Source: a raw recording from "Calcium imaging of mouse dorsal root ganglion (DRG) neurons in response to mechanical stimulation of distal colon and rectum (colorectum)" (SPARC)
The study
The authors remove the mouse colorectum with its nerves and DRGs still attached, keep them in warm Krebs solution, stimulate the colorectum mechanically or chemically, and image whole ganglia to characterise the sensitivity of colorectal afferents and locate their cell bodies.

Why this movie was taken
It is one of many recordings made across ganglia, animals and stimuli, and was not chosen for what it shows. It films the T13 ganglion of a female mouse (15.7 weeks, saline group). VGLUT2 sensory neurons express GCaMP6f (brighter when calcium rises); widefield. The stimulus, read from the file name, is probably graded colorectal distension (steps from 15 to 60 mmHg); onset times are not recorded. Only a small share of a ganglion's neurons serve the colon. Top: fluorescence as deposited, reduced in size. Bottom: the same field, aligned, showing each spot's rise over its baseline relative to its surroundings (black none, white 4%), lightly smoothed; it hides field-wide changes, and focus shifts, movement, debris or dust can light it up. 175 frames, 0 to 34.8 s, about 0.2 s apart, one in 12 kept, so brief events can be missed. The record's frame rate and pixel size do not fit this file; scale unknown.

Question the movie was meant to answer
Do any neurons in this ganglion change their calcium signal during the recording, and if so, where and when?

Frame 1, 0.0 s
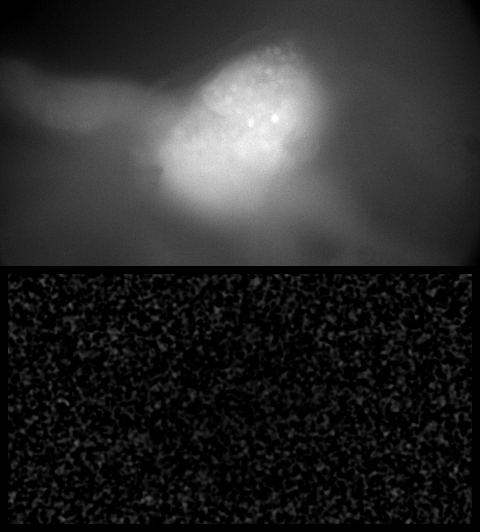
The T13 ganglion houses the cell bodies of sensory neurons whose single axon splits in two, one branch running out to skin, muscle or viscera and the other to the spinal cord. The glowing oval is packed with VGLUT2 neurons carrying GCaMP6f; round somata can be told apart near one end, while light from deeper cells blurs the rest. A dimmer trunk of axons, spinal nerve or root, leaves one side, and a fainter one probably leaves the other.

When the colorectum stretches, mechanosensitive channels in the afferent endings depolarise them and spikes travel to the ganglion. Where spikes invade the soma, voltage-gated calcium channels open and GCaMP6f brightens, typically within a fraction of a second, then fades over a second or more. The distension probably given here asks which few somata belong to colonic afferents and at what pressure they fire.

For now the ganglion looks quiet: the change map shows only fine noise, with no soma-sized rise inside it. Two somata near the middle already outshine their neighbours, but steady brightness may mean more indicator, higher resting calcium or a cell in poor health, so it is not evidence of firing. A faint arc in the map lies outside the ganglion and is probably not neuronal.

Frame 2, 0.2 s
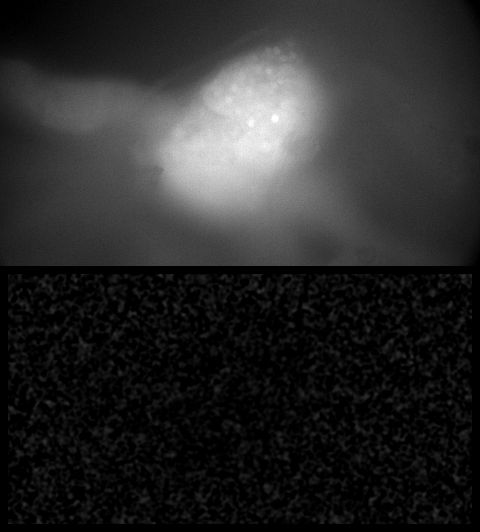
The ganglion's neurons stay at rest over this fifth of a second: no soma rises above the fine noise in the change map, and the two bright somata near the middle keep their brightness without adding to it, as expected if their glow is resting indicator signal and not a burst of firing.

The faint arc outside the ganglion has faded back into the speckle, which supports reading it as noise or debris and not as axonal calcium. Silence here cannot yet be called insensitivity. The colorectum may not have been stretched yet, and a neuron firing one or two spikes could raise its somatic calcium too little to show through the haze of light from deeper cells.

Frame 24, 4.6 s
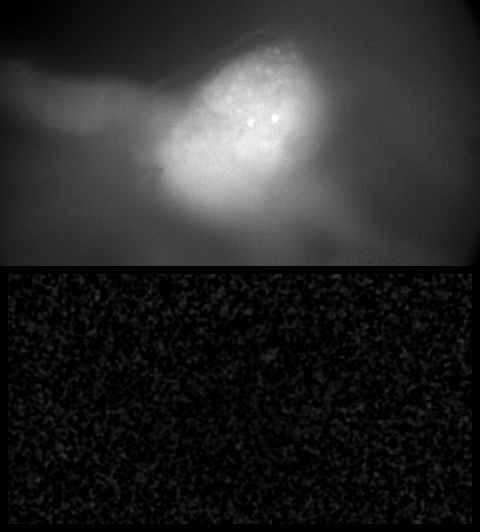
The ganglion stays at rest for most of these four seconds, and then one small spot becomes a candidate for activity. At 4.6 s a faint patch, about a soma or two across, stands slightly above the noise inside the ganglion, between the two bright somata and the end where round cell bodies can be told apart. It was not there at 3.8 s.

If real, it would be one neuron, or two neighbours, letting in calcium as spikes reach the soma. The rise is well under 1%, but out-of-focus light from the cells below would dilute even a larger response. It is so close to the flicker elsewhere that chance noise or a slight focus shift explains it equally well. Calcium from a real burst should stay up or keep climbing in the next frames, whereas noise should vanish. The two bright somata still add nothing to their steady glow.

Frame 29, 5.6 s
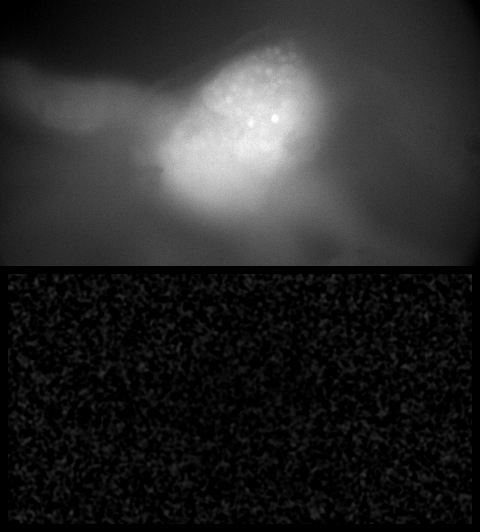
The candidate neuron does not sustain its signal, and the ganglion is back at rest. The faint patch between the two bright somata and the end with distinct cell bodies is still just visible at 4.8 s, but has sunk into the noise by 5.0 s and does not return by 5.6 s.

A burst of spikes would load the soma with calcium that pumps and buffers usually take a second or more to clear, so so brief a rise argues against sustained firing. Its presence at the same place in two successive frames makes pure chance a little less likely, yet a small focus shift or tissue movement could do the same. One or two spikes in a single neuron remain possible but unproven.

No other soma rises, and the two bright ones stay steady. Nothing here suggests that a group of colonic afferents has been recruited, whether or not distension has begun.

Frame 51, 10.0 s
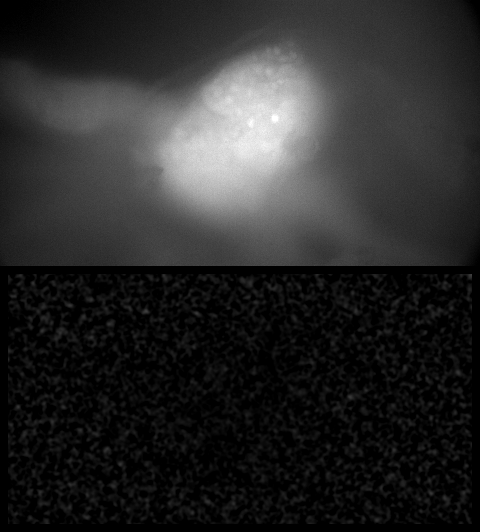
The ganglion's neurons remain mostly at rest through these 4.4 seconds. No soma-sized rise stands clear of the noise in any single frame, and the earlier candidate between the two bright somata and the end with distinct cell bodies does not convincingly come back. That weakens the case for a neuron firing repeatedly, though a single brief discharge still cannot be excluded.

One neuron near the ganglion margin on the axon-trunk side may be gaining a little calcium. Averaged over 8 to 10 s, its spot sits about 0.4% above its level in the first 5 s, more than any other place in the ganglion. Such a small, gradual excess could be sparse firing, or slow drift at this edge.

The slightly stronger specks at 10.0 s lie mostly over the dim axon trunk and the tissue around it. They do not line up along the axons or persist, so they are probably noise, which is proportionally larger where there is little light.

The two bright somata show no visible rise. Either distension has not begun, or its pressure is still below the threshold of most colonic afferents here, or their somatic calcium rises are too small to see.

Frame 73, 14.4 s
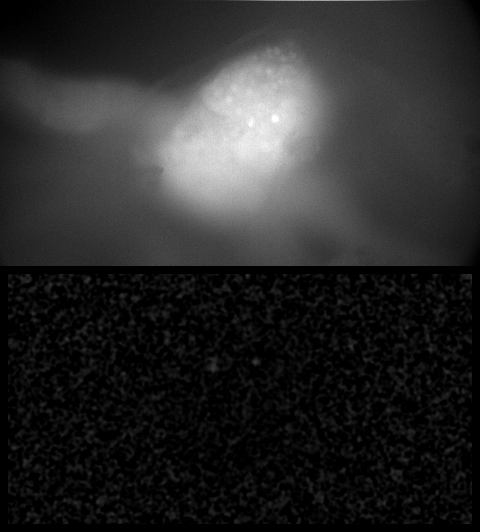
Two neurons probably start to take up calcium, each seen as a spot about a soma across, and they are the best candidates so far. The first lies near the ganglion margin on the axon-trunk side. Its weak excess, about 0.5% around 10 to 11 s, sinks by 12 s; from about 13 s it climbs steadily to about 0.8%. The second, between the two bright somata and the end with distinct cell bodies, appears at 14.2 to 14.4 s. It lies nearly two soma-widths from the 4.6 s candidate, nearer the trunk side, so it is probably a different cell.

A climb over a second fits repeated spikes each adding calcium faster than the soma clears it. Two somata rising about a second apart would suit a shared input such as distension, though spontaneous firing is possible.

Each rise is only about 1%, but the ganglion moves by less than a thirtieth of a soma-width over these seconds and its sharpness does not change, so movement or refocusing is an unlikely cause. The two brightest somata and most others stay flat, which argues for selective activity.

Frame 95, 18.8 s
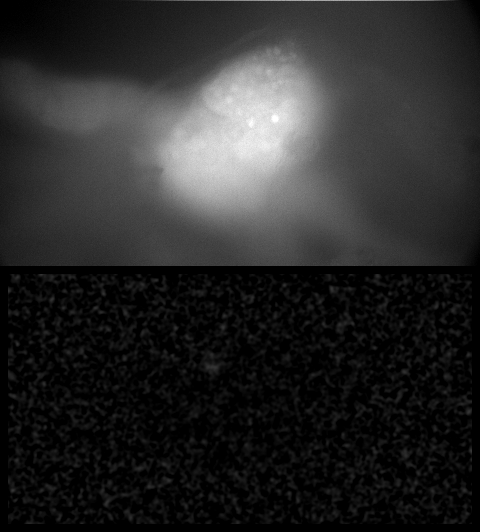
The neuron near the ganglion margin on the axon-trunk side keeps its calcium raised: its spot stays in the same place throughout these 4.4 s, creeping up to about 0.9–1%, far above any fluctuation elsewhere in the ganglion. In similar preparations somatic GCaMP6f returns to baseline within 1–2 s and begins to summate above 0.5 Hz (PMC6513768), so a rise held this long suits continued firing. A slowly adapting afferent under steady stretch could do this, but so could spontaneous firing. The spot looks briefly more diffuse at 18.8 s, so some out-of-focus light from a deeper cell remains possible.

The second candidate behaves differently. Its first rise lasts to about 15.4 s, is nearly gone from 15.6 to 16.4 s, returns by 16.8 s, is strongest at 17.4 to 17.6 s and has faded by 18.2 s. Both rises reach about 1% at exactly the same place, roughly three times the strongest noise elsewhere, so this is probably one soma firing two short bursts, with calcium cleared between them.

One cell holding and the other pausing means that, if they share an input, they do not follow it in the same way. The rest of the ganglion stays quiet.

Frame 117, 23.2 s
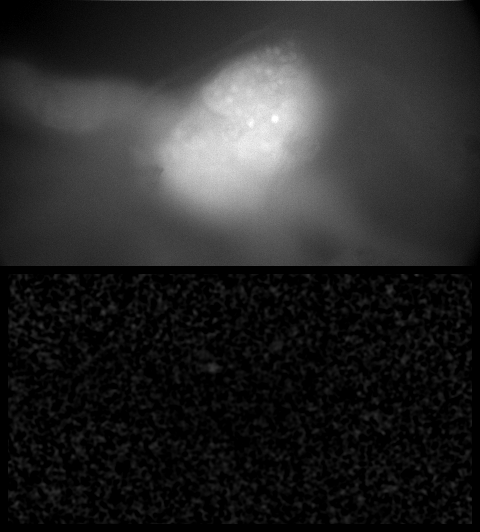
The neuron near the ganglion margin on the axon-trunk side probably still holds its calcium above baseline, now about ten seconds after its clear rise began. The spot is more compact and strongest, about 1%, from 19.2 to 21.2 s, then eases to about 0.7% and stays in place through 23.2 s. Its width matches the somata that can be told apart, so one cell is more likely than the diffuse look at 18.8 s suggested.

A single burst would normally be cleared within a few seconds, so a plateau this long would need continued firing, or slow calcium handling in this cell. The sag could be adaptation to a maintained stretch or slower spontaneous firing. The ganglion stays within about a hundredth of a soma-width of its place, so a shift of its edge is an unlikely cause.

The second candidate stays at rest. A faint patch at 23.2 s lies nearly four soma-widths from it, toward the end with distinct cell bodies, and is no stronger than noise elsewhere in the ganglion, so it is not a return of that cell. Other somata, including the two brightest, stay flat, and there is no sign of wider recruitment.

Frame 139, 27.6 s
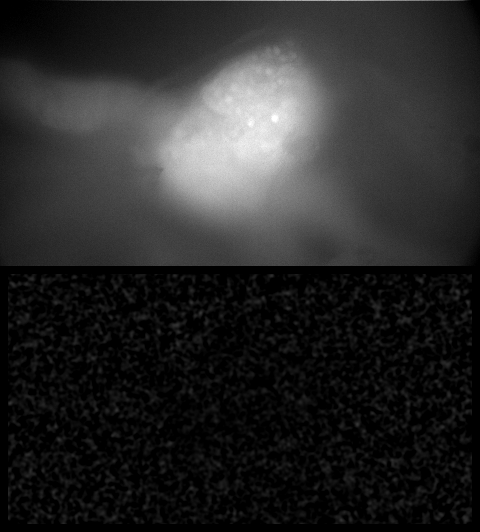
The neuron near the ganglion margin on the axon-trunk side probably returns toward resting calcium. Its spot holds about 0.75% to 25.0 s, weakens by 25.4 s and is close to the noise from 26.2 s, about 13 s after its climb began. Slower or stopped firing would let pumps and buffers win over calcium entry. It could mark the end of a distension step, adaptation or the end of spontaneous firing.

The second candidate fires again, probably in one more short burst: its compact spot grows from 24.6 s, reaches about 0.9% at 25.2 to 25.6 s at the same place as before, and fades by 26 s. A third candidate then appears beside it from 26.2 to 26.6 s, nearly two soma-widths farther from the trunk side, so it is probably a neighbouring neuron. Its rise, about 0.7%, is only just above the strongest noise.

A patch about three somata wide also builds at the blurred end, is strongest from 25 to 26 s and fades by about 27.5 s. It stays in place, which fits a deep, out-of-focus neuron better than drifting debris. The ganglion shifts by about 0.2% of its length from 24.4 s, so movement may contribute to these weaker signals. By 27.6 s no soma stands out.

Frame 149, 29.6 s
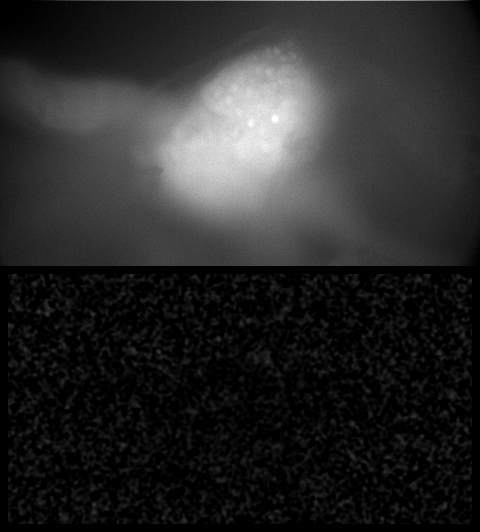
The third candidate, beside the second and nearly two soma-widths farther from the trunk side, probably lets in calcium. Its spot is absent at 27.6 s, visible by 28.0 s, strongest at about 0.8% from 28.2 to 28.4 s, and weakens by 29.0 s without quite vanishing. A rise within half a second and a slower, partial fade suit a short run of spikes reaching one soma, with pumps and buffers then working on the calcium.

It is at the site that brightened briefly at 26.2 to 26.6 s, which makes chance less likely than I judged then. The second candidate's own site is at rest during this rise, so two cells are taking turns rather than one firing repeatedly. At 29.6 s the weak, diffuse patch is really two spots side by side: the third cell still raised, and the second cell perhaps slightly, within the noise.

The ganglion slips back by a small fraction of a soma-width at about 29 s, and neither site jumps with it, which argues against movement as the cause. Firing could be spontaneous or driven by changing tension in the gut wall. The trunk-side neuron stays near rest, and no wider group of somata joins in.

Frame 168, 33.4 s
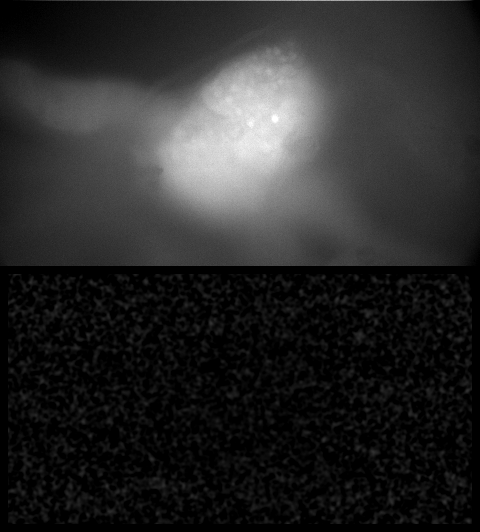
The third candidate neuron, beside the second and farther from the trunk side, probably takes up calcium once more and then rests. Its part of the weak double patch at 29.6 s strengthens into a compact, soma-sized spot of about 0.8% at 30.2 to 30.4 s, weakens by 30.8 s and is no longer distinct from noise after 31 s. This supports reading the 29.6 s patch as the start of another small discharge in this cell. The slight brightening at the second candidate's site fades by 30.6 s and never clears the noise.

The new peak comes about two seconds after the previous one, with calcium only partly cleared in between, as expected when spikes keep arriving at a low rate. The ganglion barely moves during this rise, so a recurring shift is an unlikely cause. Without the pressure trace, its link to distension remains a guess.

From about 32 to 33.4 s no soma stands out. The trunk-side neuron stays at rest, and the faint patches at 33.4 s lie outside the ganglion, so they are probably noise.

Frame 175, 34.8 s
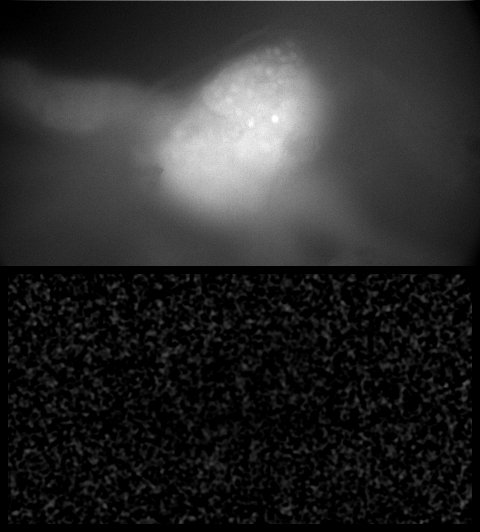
The ganglion's in-focus neurons end the recording at rest. None of the three candidates rises again between 33.4 and 34.8 s. A faint, broad patch returns at the blurred end at about 34.6 s, in the place that brightened around 25 s. It is wider than a soma but stronger than any equally broad fluctuation elsewhere in the ganglion, so it may be a deep, out-of-focus neuron, though a fixed speck in the light path remains possible. At 34.8 s the speckle coarsens inside and outside the ganglion alike, which points to the measurement and not to calcium.

Over the whole movie, three neurons probably changed their calcium: the trunk-side cell held a plateau of about 12 s from 13 s; a second fired short bursts at 14 to 15, 17 and 25 s; and its neighbour rose at 28 and 30 s after a brief hint at 26 s. All were about 1% or less. Such sparse activity would suit a ganglion with few colonic afferents, but without the pressure trace none of these cells can be called one.

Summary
The T13 ganglion holds sensory somata whose peripheral endings turn stretch or other stimuli into spikes. When spikes invade a soma, calcium enters and GCaMP6f brightens, then pumps and buffers restore rest. Here the ganglion stayed mostly quiet for 34.8 s. A faint patch at 4.6–4.8 s could not be told from noise. A neuron near the margin on the axon-trunk side, perhaps slightly raised from 8 to 11 s, climbed from about 13 s, held about 1%, eased to 0.75% by 25 s and was near the noise from 26.2 s. A second, between the two bright somata and the end with distinct cell bodies, rose in short bursts at 14.2–15.4, 16.6–18 and 24.6–25.8 s. Its neighbour, nearly two soma-widths farther from the trunk side, rose at 28.0–29 s and again around 30.2 s, after a weak rise at 26.2–26.6 s. A broad patch at the blurred end around 25 s and at 34.6 s may be a deep neuron. Whether distension drove any of them is unknown.

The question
Yes, probably: three neurons changed their calcium, and a deep fourth is possible. The three sites are the strongest in the whole field, and each rises at a fixed place by 0.7–1%, about two to four times the largest fluctuation elsewhere in the ganglion; the trunk-side cell is the surest and the third the weakest. None is obvious to the eye in the raw fluorescence, but all three appear when it is measured directly. The tissue moved by less than a twentieth of a soma-width and kept its sharpness, so movement is an unlikely cause of the larger rises. A brief brightening at 3–6 s affected ganglion and background alike, so it reports illumination, not calcium. Another recording of the set, of an L6 ganglion during distension, shows ten or more somata rising by 2.5–6%; recruitment like that would have been obvious here. Small signals under the haze and brief events could still be missed, and without onset times no response can be tied to pressure.

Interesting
1. The trunk-side neuron kept its signal for about 12 s, then recovered. In similar preparations GCaMP6f returns to baseline within 1–2 s and summates above 0.5 Hz (PMC6513768), so continued firing is the simplest reading, during stretch or spontaneously. That study used 5 s pressure steps, so this rise, if evoked, would span more than one. Splanchnic muscular afferents, the route expected at T13, adapt faster than pelvic ones (PMC6288476), which makes one long maintained response less typical. I am fairly sure the signal is real and moderately sure it is firing. Aligning it with the pressure trace and blocking the nerve with lidocaine, which silences spontaneous DRG calcium signals (PMC11017743), would test it.

2. The second and third neurons are neighbours that fired at different times, not one cell firing repeatedly. They could be afferents with different thresholds, or spontaneously active cells. Gut contractions are less likely if the bath held nifedipine, as in this kind of preparation (PMC6513768). I am fairly sure of the second and moderately sure of the third, because in another recording a signal beside the third ended as the tissue slid. Recording without distension, then repeating the steps, would separate these ideas.

3. The two brightest somata showed no transient. The brighter one saturates the displayed fluorescence, so its flatness rests on the change map. They may have high indicator expression, high resting calcium or poor health. Brief high-potassium solution or nerve stimulation at the end would show whether they can respond.

